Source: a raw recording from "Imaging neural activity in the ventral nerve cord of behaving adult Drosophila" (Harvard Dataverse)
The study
The authors open the dorsal thorax of tethered adult flies and use two-photon microscopy to record nerve cord neurons and neck-connective axons while the legs move freely on a floating ball.

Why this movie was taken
It is one whole trial of many recorded to find when Moonwalker Ascending Neurons (MANs), which project from nerve cord to brain, are active; it was not chosen for its content. Left: x-z cross-section of the neck connective, depth vertical, 0.104 µm/px horizontally. The line labels a dorsal and a ventral MAN pair; spots are not individually identified and may include other axons. Cyan is GCaMP6s (calcium), red tdTomato (activity-independent), white both; shared shifts or changes suggest tissue motion, which is uncorrected. Right: infrared side view; yellow is a computed tint on pixels that moved; black means no video. Frames are 0.821 s apart, 0-245.4 s, averaging two scans with one camera snapshot, so steps and walking direction are not resolved. Air puffs: 21.9, 64.8, 76.4, 84.2, 104.8, 127.7, 184.1, 186.5, 187.8, 189.9, 209.1, 220.4, 224.5, 235.0 s. The fly's left/right is unrecorded.

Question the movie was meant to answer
Does calcium in these axons change during the trial, in which spots, and does any change relate to the fly's movements?

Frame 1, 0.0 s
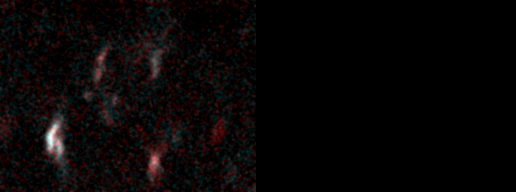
The neck connective is the fly's cable between brain and nerve cord. Descending axons carry motor commands through it, and ascending axons carry reports of body state or action back to the brain. Moonwalker Ascending Neurons belong to the second group, and this trial asks when they are active in a fly whose legs can move and which is occasionally startled by air puffs. When an axon spikes, calcium enters and GCaMP6s brightens within a fraction of a second, then fades over a second or more. tdTomato in the same axons ignores calcium, so GCaMP6s rising alone is the useful sign.

Here the labelled axons are cut across. A superficial pair of dim profiles is probably the dorsal MAN pair. Deeper lie a bright profile with strong signal from both markers, a second dominated by tdTomato, and fainter spots, so the ventral pair cannot be assigned securely. Their vertical stretch partly reflects poor depth resolution.

The bright ventral axon could hold more calcium, but it may simply express more of both proteins or sit better in focus; one frame cannot decide. This is therefore a baseline. The first puff is 21.9 s away, and no behaviour video exists yet, so whether the fly is resting or walking is unknown.

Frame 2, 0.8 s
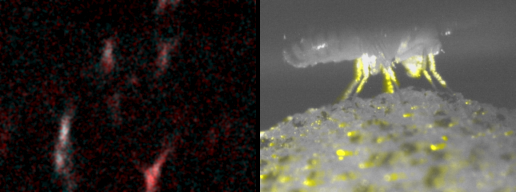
The fly is moving its legs before any puff, so this bout is spontaneous. Several legs and the ball's surface carry the motion tint, which suggests that the legs are turning the ball, probably in walking, though its direction cannot be read.

The neck connective shifts and deforms at the same time. The dorsal pair moves toward the surface, the bright ventral axon narrows and dims in both markers, and the tdTomato-dominated ventral profile becomes brighter and forked. Another profile enters at the superficial edge. Because tdTomato does not report calcium, changes this large in it mean that different stretches of axon have moved through the imaging plane, probably as leg and body muscles tug on the neck.

No axon shows a convincing GCaMP6s rise of its own. The bright ventral axon's GCaMP6s falls somewhat more than its tdTomato, which could be calcium decaying, but motion explains it as easily. Movement alone therefore has not visibly recruited the MANs here.

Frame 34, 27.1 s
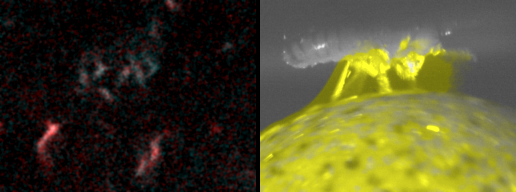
The fly stops almost at once and stands nearly still from about 1.6 to 20.5 s, and calcium probably drains from its axons. The dorsal pair loses GCaMP6s relative to tdTomato within about 5 s. The shallower ventral axon, the bright one at 0.0 s, gains a little at 1.6-2.5 s, stays GCaMP6s-rich until about 7 s with the legs still, and reaches its low level only by about 13 s. tdTomato persists, so motion alone explains this poorly. The earlier view that movement had not recruited these axons was too firm: the first frames may have caught calcium already raised.

The 21.9 s puff brings vigorous stepping, yet both dorsal profiles stay tdTomato-dominated to 23.0 s. GCaMP6s then jumps in both at 23.8 s, about 2 s after the puff, as stepping slackens with the legs drawn under the body. It stays high to 26.3 s and is already weakening at 27.1 s although the fly runs on. This delay suits a change in leg action better than the air itself, though one event cannot separate them. Both ventral profiles remain mostly tdTomato. The dorsal profiles are broken into loops at 27.1 s, so motion adds to their dimming.

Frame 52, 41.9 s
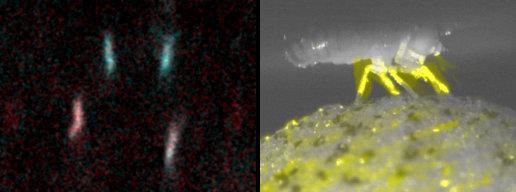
Calcium probably rises again in both dorsal MAN profiles as the fly breaks off a vigorous run, about 19 s after the last puff. From 29.5 to 39.4 s the pair is mostly tdTomato during fast ball rotation, so sustained running is not enough. GCaMP6s gains in both at 41.0 s, as the ball slows, and dominates by 41.9 s while tdTomato stays weak. Better focus alone should brighten both markers. The ball has nearly stopped, but several legs still move and the feet reach forward, as if the fly were pushing against the ball. This resembles the rise at 23.8 s, which also came as stepping slackened.

In other work, activating MANs promotes backward walking, and recordings from this line show strong activity in pushing on the ball and backward walking, with weaker activity in forward walking (PMC10076225). Pushing is therefore a reasonable guess here, but direction is unreadable.

The shallower ventral axon behaves differently. It gains GCaMP6s at 28.7-29.5 s and more strongly from 33.6 s, just before a slight slowing, peaks at 34.5-35.3 s and declines only gradually through renewed running. Its counterpart stays tdTomato-dominated. This is probably a calcium transient, though its distorted shape leaves some room for motion.

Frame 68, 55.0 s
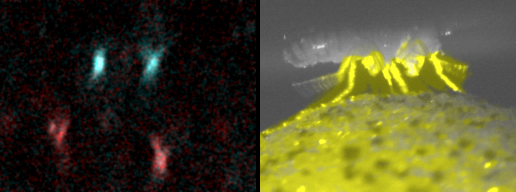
The dorsal MAN pair holds high calcium for about 13 s, without a puff and across several changes of pace. GCaMP6s dominates both dorsal profiles from 42.7 to 55.0 s, dips modestly at 45.1 s with connective distortion, and reaches its highest level at 47.6-48.4 s, while tdTomato stays weak. Because GCaMP6s fades within seconds, this probably needs repeated or sustained spiking. The state spans fast ball rotation at 44.3 s, a near-complete stop with the feet forward at 46.8 s, another at 51.7 s and vigorous stepping at 55.0 s, so a stop signal looks too narrow. A longer-lasting behavioural or postural state, perhaps with repeated pushing on the ball, fits better, though that is a guess.

The ventral axons differ from each other. The deeper one gains GCaMP6s together with the dorsal pair and keeps it until about 48 s, through running and stopping, then returns toward tdTomato by 50.9 s while dorsal calcium stays high. The shallower one fades steadily to low calcium. Tissue motion alone would not easily produce these different balances.

Paired copies of the dorsal profiles at 46.0 and 48.4 s probably come from movement between the two averaged scans, so earlier broken shapes need not mean extra axons.

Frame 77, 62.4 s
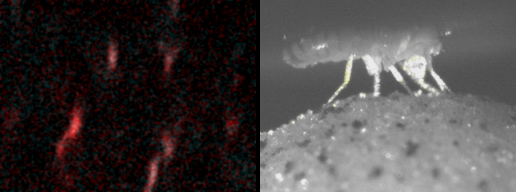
The fly stops walking on its own, before the next puff, and calcium in the dorsal MAN pair probably falls back toward baseline. GCaMP6s still dominates both profiles at 55.8 s, has weakened by 57.5 s while the legs still move vigorously, and is low by 62.4 s, when tdTomato remains visible in both. Dorsal calcium therefore begins falling before the ball stops at 59.1 s. This weakens the stop-signal idea further and fits a sustained state that ends around the close of the bout.

The deeper ventral axon does the reverse. Its GCaMP6s rises by 56.6-57.5 s, remains high at 59.1 s as only a front leg still clearly moves, then fades during standing; its counterpart stays tdTomato-dominated. The surge at 34.5 s was in that counterpart, so the two ventral axons have so far been active at different times. The deeper axon's high signal during fast rotation at 44.3 s argues against a pure stop signal in it. The connective still shifts while the legs are quiet, so part of the brightening may be motion, but the changing marker balance favours calcium.

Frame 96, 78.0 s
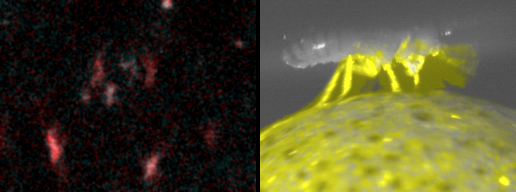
The fly changes from walking to what is probably grooming, then runs again after a second puff, and the dorsal MAN pair stays mostly quiet through the grooming. Around the 64.8 s puff several legs step and the ball turns. From 67.3 to 75.5 s the middle and hind legs hold still while the front legs reach off the ball and move ahead of the head, as in leg rubbing or head cleaning. Both dorsal profiles are then mainly tdTomato, apart from a slight GCaMP6s gain in one at 64.8 and 67.3 s, so moving the front legs is evidently not enough to recruit them.

By 78.0 s, 1.6 s after the 76.4 s puff, the fly is running fast. Paler spots appear beside and below the dorsal profiles, but they carry both markers and the connective has shifted, so displaced copies or other axons are likelier than a clear MAN response. The ventral axons also pale slightly, too little to call activity.

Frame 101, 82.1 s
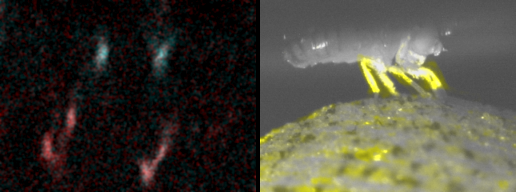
The dorsal MAN pair probably becomes active again as the fly breaks off its post-puff run. At 78.8 s both dorsal profiles are still mainly tdTomato while the legs step vigorously. GCaMP6s gains first in one at 79.6 s, then in both by 80.4 s with the ball turning fast. By 82.1 s it dominates both while tdTomato stays weak, which tissue shift alone explains poorly. The ball has nearly stopped by then, and the hind legs, earlier stretched behind, are drawn under the body and still moving.

The rise therefore seems to start before the stop and more than 3 s after the 76.4 s puff, so it is unlikely to be a prompt response to air. The pattern resembles 41.9 s and revives a link with stopping or posture, perhaps as the onset of the longer state seen until 55 s.

Both ventral axons pale modestly at 79.6 and 80.4 s, then return toward tdTomato. Their bent shapes at 82.1 s fit movement of the connective.

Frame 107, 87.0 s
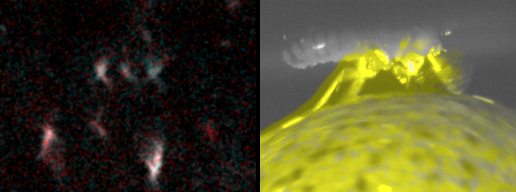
The dorsal MAN pair probably reaches its highest calcium of this episode while the fly stands with its feet reaching forward, then loses it some 2 s into a puff-triggered run. At 82.9 and 83.7 s the ball barely moves, yet GCaMP6s dominates both dorsal profiles more strongly than at 82.1 s, so stepping is not required. Because these profiles faded during the rest from 1.6 to 20.5 s, standing alone does not explain it either; bracing or pushing against the ball, or another postural state, remains plausible.

By 84.5 s, just after the 84.2 s puff, the legs step vigorously and the ball spins. Dorsal GCaMP6s shows no added rise. Its absolute signal drops, but the marker balance holds almost unchanged to 86.2 s, so much of that early dimming is motion; looped profiles at 85.4 s show how strongly the connective moves. Relative GCaMP6s falls only at 87.0 s, as decay after firing stops would produce.

The deeper ventral axon gains GCaMP6s at 86.2 and 87.0 s, during fast running, which further weakens a slowing signal there. Its shape and overall brightness also change, so calcium is probable but not certain.

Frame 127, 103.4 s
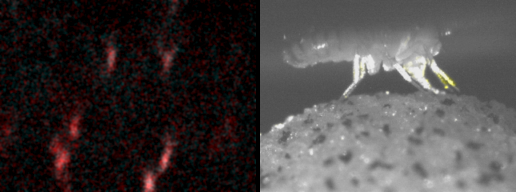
The dorsal MAN pair probably fires again in the middle of a walking bout, then falls quiet before the fly stops. From 87.8 to 91.1 s both dorsal profiles are pale and mixed, doubled at times by movement between scans. Relative GCaMP6s climbs at 91.9 s, during a momentary slackening of legs and ball, dominates both profiles by 92.7 s, and remains strong at 95.2 s with running back at full pace. A small profile between them stays weighted toward tdTomato, so tissue shift alone is an unlikely cause. The rise comes more than 7 s after the 84.2 s puff, too late for a prompt response to air. It again accompanies a brief check in stepping, as at 23.8 and 41.0 s.

GCaMP6s is already weaker at 97.7 s during vigorous stepping, and little remains at 101.0 s as the ball slows. This repeats the pattern near 60 s, so coming to a halt does not itself recruit the pair; pushing, direction or posture within walking remains possible.

Both ventral axons carry mixed signal through 92.7 and 95.2 s, including the usually tdTomato-dominated one, so calcium may rise there too. By 103.4 s the fly stands, moving only a front leg, and all four profiles are mainly tdTomato, probably near baseline.

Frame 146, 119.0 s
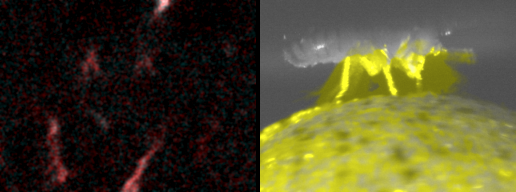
The fly now walks in bouts, yet the dorsal MAN pair stays mostly quiet. The legs step and the ball turns with the 104.8 s puff and for a few seconds after. The fly then stands from about 109 to 111 s and is starting to move its legs again at 111.6 s. Movement surges by 114.1 s, nearly stops at 116.5 s and surges again at 119.0 s, the last two surges without another puff. Both dorsal profiles remain mainly tdTomato. One pales slightly at 116.5 s, far short of the GCaMP6s dominance at 92.7 s. Fast running, a full stop and slowing therefore do not reliably recruit the pair, which favours a more selective state, perhaps pushing, direction or posture.

A faint profile between the ventral axons, clearest from 108.3 s, carries relatively more GCaMP6s than they do. It may be another axon with raised calcium, or one shifted into the plane. The superficial profile at 105.9 and 119.0 s is bright in both markers, so tissue movement probably brings it into view. The ventral axons bend and fork but stay mostly tdTomato, with no clear calcium rise.

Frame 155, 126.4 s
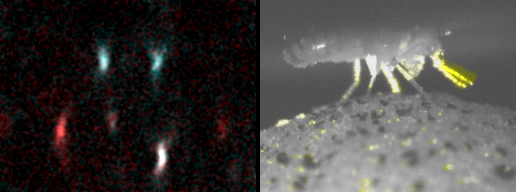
The dorsal MAN pair probably fires again as the fly ends a running bout, with no puff since 104.8 s. Both dorsal profiles are mainly tdTomato at 119.8 s, turn mixed by 121.5 s, and are dominated by GCaMP6s at 123.1 s, while legs and ball still move fast. Calcium stays high through 123.9 and 124.8 s as the ball slows, and at 126.4 s, when the fly stands with a front leg raised and moving.

As at 41.9 and 82.1 s, the rise leads the stop, so these axons may report a change in walking or posture that precedes halting. The stops near 60 and 101 s came with falling calcium, so halting itself is not the trigger.

One ventral axon also gains GCaMP6s by 123.9 s. At 126.4 s it is bright in both markers, so better focus probably contributes. Its counterpart stays tdTomato-dominated, which argues against a shift in marker balance across the whole connective.

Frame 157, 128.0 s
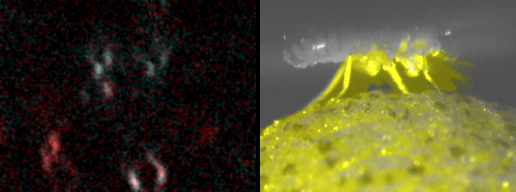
The puff at 127.7 s sends the fly from near-standing into vigorous running, but the dorsal MAN pair shows no added calcium. The legs already shift at 127.2 s, with the ball almost still, so some leg movement precedes the air. By 128.0 s several legs step and the ball turns fast. GCaMP6s still dominates both dorsal profiles at 127.2 s but is dimmer, so calcium may have begun to ease before the puff; by 128.0 s they are weak and more mixed. As after the 84.2 s puff, neither air nor the start of running gives a prompt boost, and one frame into the run cannot show whether the active state is ending.

The connective moves strongly as the legs push off. Both dorsal profiles and the bright ventral axon appear doubled, and the tdTomato-dominated ventral axon is distorted, so much of the dimming at 128.0 s is probably motion. The bright ventral axon loses signal in both markers, leaving no clear calcium change there.

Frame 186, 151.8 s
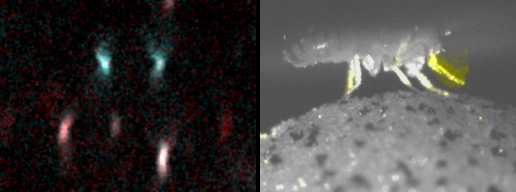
The dorsal MAN pair probably falls silent during sustained running, then fires again as that run breaks off, with no further puff. GCaMP6s dominates both dorsal profiles from 129.7 to 132.1 s despite vigorous stepping. By 136.2 and 139.5 s tdTomato dominates the pair while the run continues, consistent with calcium returning toward baseline.

Relative GCaMP6s climbs from 141.2 s, as the ball begins to slow, through a slackening of the legs at 142.0 s, and is high by 144.4 s, when the fly briefly stands. It stays high through renewed stepping at 146-148 s, another short stop at 150.2 s and standing with a moving front leg at 151.8 s. The rise again starts at a break in stepping, while the active state then spans running and standing alike. Pushing, a change of direction or posture could each do this; walking or halting alone does not fit.

The deeper ventral axon gains relative GCaMP6s too, by 142.8-143.6 s and again at 148.5-151.0 s, so calcium probably rises there in partial step with the dorsal pair. Its counterpart gains less, mainly around 149-151 s. Both are displaced at times, and better focus probably adds brightness at 151.8 s.

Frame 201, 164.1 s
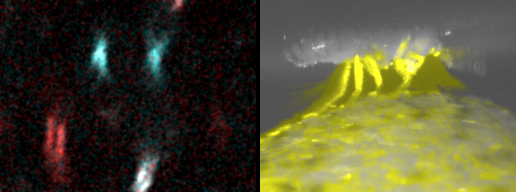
Calcium in the dorsal MAN pair probably falls only partway as the fly shifts its legs and stands, then climbs again with a spontaneous run; no puff has come since 127.7 s. Both dorsal profiles are dim and mixed at 154.3 s, and still at 155.9 s with the ball stopped, though distortion adds to the dimming. They remain clearly richer in GCaMP6s than in the quiet walking at 119.0 s, so firing may have continued at a lower rate. Stepping restarts at 156.8 s, and by 157.6 s legs and ball move fast and GCaMP6s dominates both. It stays dominant through slower stepping and renewed running to 164.1 s, so spiking is probably sustained or repeated.

Here the rise accompanies the start of a run, so a link with breaks in stepping is not the whole story. Because other runs left the pair quiet, the kind of walking, perhaps its direction or an added push, may matter more than its vigour.

The deeper ventral axon gains GCaMP6s gradually from 158.4 s, soon after the dorsal pair, becomes GCaMP6s-rich by 162.5 s and stays pale and bright at 164.1 s. Its counterpart remains mostly tdTomato, so calcium probably rises in the first, although both are displaced.

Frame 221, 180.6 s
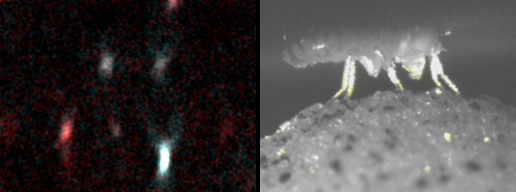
The dorsal MAN pair probably stays active through most of this spontaneous run, then loses calcium as the fly comes to a stop. GCaMP6s dominates both dorsal profiles through 172.4 s despite bending and doubling, so the state that began by 157.6 s lasts about 15 s, much like the one before 55 s. Both profiles turn mixed at 174.8-176.5 s while the legs still step, regain GCaMP6s at 178.1 s as the ball slows, and are dim and mixed at 180.6 s, when the fly stands nearly still. A second, briefer burst of spiking could explain this dip and recovery. That burst comes with slowing, but calcium falls in the stand that follows, which argues against a halting signal.

The deeper ventral axon stays rich in GCaMP6s from 165 s onward, through fast running, slowing and the first second of standing, with only small fluctuations in marker balance. It does not share the dorsal dip at 175-176 s, so the two follow partly different inputs. Its counterpart is mostly tdTomato, so sustained calcium is likely, although better focus probably adds brightness during standing. Activity in both running and standing fits no simple movement or stop signal.

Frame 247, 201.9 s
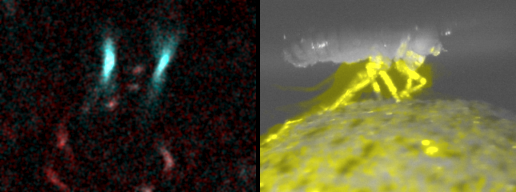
The dorsal MAN pair probably stays quiet through four puffs and the movement around them, then fires strongly later in the same active period. By 183.8 s, about when the first puff is due, the legs are moving and both dorsal profiles have faded to mainly tdTomato. They remain so at 187.9 and 191.2 s, 1.4 s or less after the latest puffs, and are only slightly paler at 194.5 s. This is the strongest evidence yet against a prompt response to air. At 195.3 s, more than 5 s after the last puff, GCaMP6s becomes dominant in both within one frame; it is stronger at 198.6 s and brighter still at 201.9 s as the ball spins fast. Small profiles between them stay weighted toward tdTomato, so tissue shift alone is unlikely. The rise comes during running with no clear break in it, so a change in the kind of walking, perhaps its direction, remains plausible.

The GCaMP6s-rich deeper ventral axon loses calcium while the dorsal pair is quiet, fading from about 184 s to tdTomato dominance by 188.8-191.2 s. It then recovers along with the dorsal pair from 195.3 s, peaking near 199 s, and is falling again by 201.9 s, although bending makes that last change less certain.

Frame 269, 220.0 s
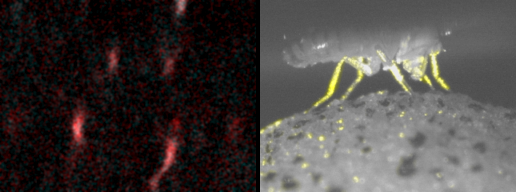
The dorsal MAN pair probably stops firing around the end of this walking bout, and its calcium then drains away over about 10 s. GCaMP6s still dominates both dorsal profiles at 205.2 s during stepping and at 206.0-207.6 s, when the fly stands with at most a front leg moving. Both markers dim together at 207.6 s, which suggests lost focus, but by 208.5 s tdTomato has recovered and GCaMP6s has not, so calcium is falling and this stop again fails to recruit the pair.

The 209.1 s puff adds nothing prompt: the dorsal profiles are weak and mixed at 210.9 s and again at 214.2 s, although the fly runs vigorously and connective motion doubles them. A slight gain at 213.4 s is far below the level at 205.2 s.

Both ventral axons do change. They pale from 211.7 s and markedly by 213.4-214.2 s, including the usually tdTomato-dominated one, so calcium probably rises in both during fast running while the dorsal pair stays largely quiet. The onset, nearly 3 s after the puff, fits the movement better than the air. The legs have nearly settled by 216.7 s, and by 220.0 s all four profiles are mainly tdTomato, a near-baseline reference just before the 220.4 s puff.

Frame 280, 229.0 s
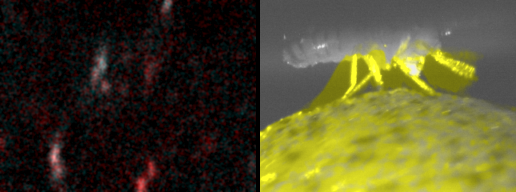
The shallower ventral axon probably fires strongly as a puff-triggered walking bout slackens, while its counterpart stays quiet. The 220.4 s puff leaves little behind: by 221.6 s mainly the front legs move, and by 223.2 s the fly stands still. The 224.5 s puff is followed by vigorous running at 224.9 s. That ventral axon, tdTomato-dominated until then, starts to pale at 225.7 s, is bright with GCaMP6s at 226.5-227.3 s as the ball slows, and is only mixed by 229.0 s, when running surges again. Because the deeper ventral axon remains tdTomato-dominated, calcium entry is likelier than movement alone. This is the axon that surged near 34.5 s, again around a slowing; the surge at 59.1 s belonged to its counterpart.

The dorsal pair does not rise together this time. One profile pales during standing at 223.2 s and stays modestly GCaMP6s-rich from 225.7 to 229.0 s, while its partner keeps its tdTomato but gains no GCaMP6s. This is the widest split between them in the trial so far. One-sided activity, perhaps with turning, is likely enough to take seriously, but displaced copies at 224.9 s show that motion could also contribute.

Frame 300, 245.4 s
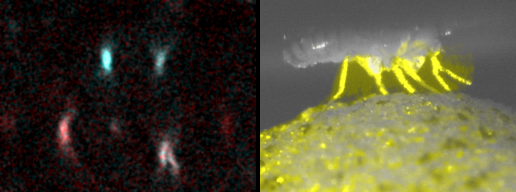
The dorsal MAN pair probably enters another long active state, starting before the last puff at 235.0 s. Both dorsal profiles gain GCaMP6s together at 230.6 s during walking, but by 234.7 s one is clearly GCaMP6s-dominated while its partner lags. Both are dominated from 237.2 s, peak around 241-243 s through fast running at 241.3 s and standing with a moving front leg at 242.9 s, and remain high as stepping resumes by 245.4 s. One profile then dims in both markers with little change in balance, so that late difference is mostly focus or motion.

The shallower ventral axon brightens a second time at 229.8-231.4 s; both markers are high at 231.4 s, but its balance stays GCaMP6s-rich, so calcium as well as focus contributes. It has faded by 234.7 s. Both ventral axons then gain GCaMP6s around 240.5-242.1 s, the deeper one more strongly, alongside the dorsal peak.

Across the trial, dorsal calcium rises in recurring episodes spanning walking and standing. Several begin when stepping is checked, but no puff, run or stop recruits the pair reliably, so pushing, walking direction or posture remains the likeliest account. The deeper ventral axon tends to follow the dorsal pair; the shallower one does not.

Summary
MANs carry signals from the nerve cord to the brain, where they could report what the legs and body are doing. GCaMP6s gains without matching tdTomato gains suggest spiking in these axons. The dorsal MAN pair alternated between quiet and active states, its two profiles changing almost in step (correlation of GCaMP6s share 0.94). It was quiet in standing at about 5-20 s and 62.4 s, probable grooming at 67.3-75.5 s and walking bouts at 105.9-119.0 s. Its calcium was high around 23.8-27 s, 41-60 s, 82-87 s, 92-98 s, 121.5-133 s, 142-180 s with partial dips near 154 and 176 s, 195-208 s and 231-245 s. The longer episodes outlasted ordinary GCaMP6s decay, which implies repeated or sustained firing. They covered fast running, slowing and standing, so walking speed alone does not explain them. Puffs often triggered running without promptly raising dorsal calcium. The deeper ventral axon tended to follow the dorsal pair (0.67), with high calcium near 44, 59 and 162-185 s. The shallower one was largely independent (0.17), with surges near 34.5 and 227 s. The connective bent, shifted and appeared doubled during vigorous movement, so some changes remain doubtful.

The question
Largely answered for calcium. It very probably changes in both dorsal profiles: tdTomato dominates them at 62.4 and 119.0 s, GCaMP6s at 164.1 s, while a faint tdTomato-rich profile beside them keeps its balance throughout. Ventral changes are likely but less secure; at 164.1 s one ventral profile is bright in both markers while its counterpart stays tdTomato-dominated. The relation to movement is only partly settled. Dorsal calcium is high in running at 164.1 s but low in running at 119.0 s, and high in standing at 83.7 s but low at 62.4 s. This argues against a simple signal for running, stopping or air puffs. Dorsal calcium tends to rise when the legs move but the ball slackens, as at 23.8, 41.0, 82.1, 91.9, 142.0 and 178.1 s, more than chance timing would give; the rises at 157.6 and 195.3 s are exceptions. Two other trials, from two other flies, show the same tendency, and a third shows none clearly. Walking direction is unresolved, so backward walking cannot be tested here.

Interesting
1. The rises at checked stepping, some with the feet reaching forward, may be the fly pushing against the ball. Published recordings from this line found MANs most active in pushing and backward walking and less in forward walking (PMC10076225). Confidence is moderate for the timing and low for pushing itself. Ball velocity and leg-joint tracking could test it.

2. The ventral axons differ: one partly shares the dorsal rhythm, the other does not. They may be the two members of a ventral pair reporting side-specific load or turning, or different cell types. Confidence is moderate for the difference and low for its meaning, because identity, expression and focus are uncertain. Lateralised expression combined with turning measurements, and silencing of leg sensory neurons, could test it.

3. Dorsal activity is unequal around 225.7-229.8 s and 234.7 s, the widest splits in the trial, with tdTomato present in both profiles. It could reflect turning or asymmetric posture; motion is still an alternative, so confidence is low to moderate. Volumetric imaging with tdTomato-normalised signals during measured left and right turns would separate these.

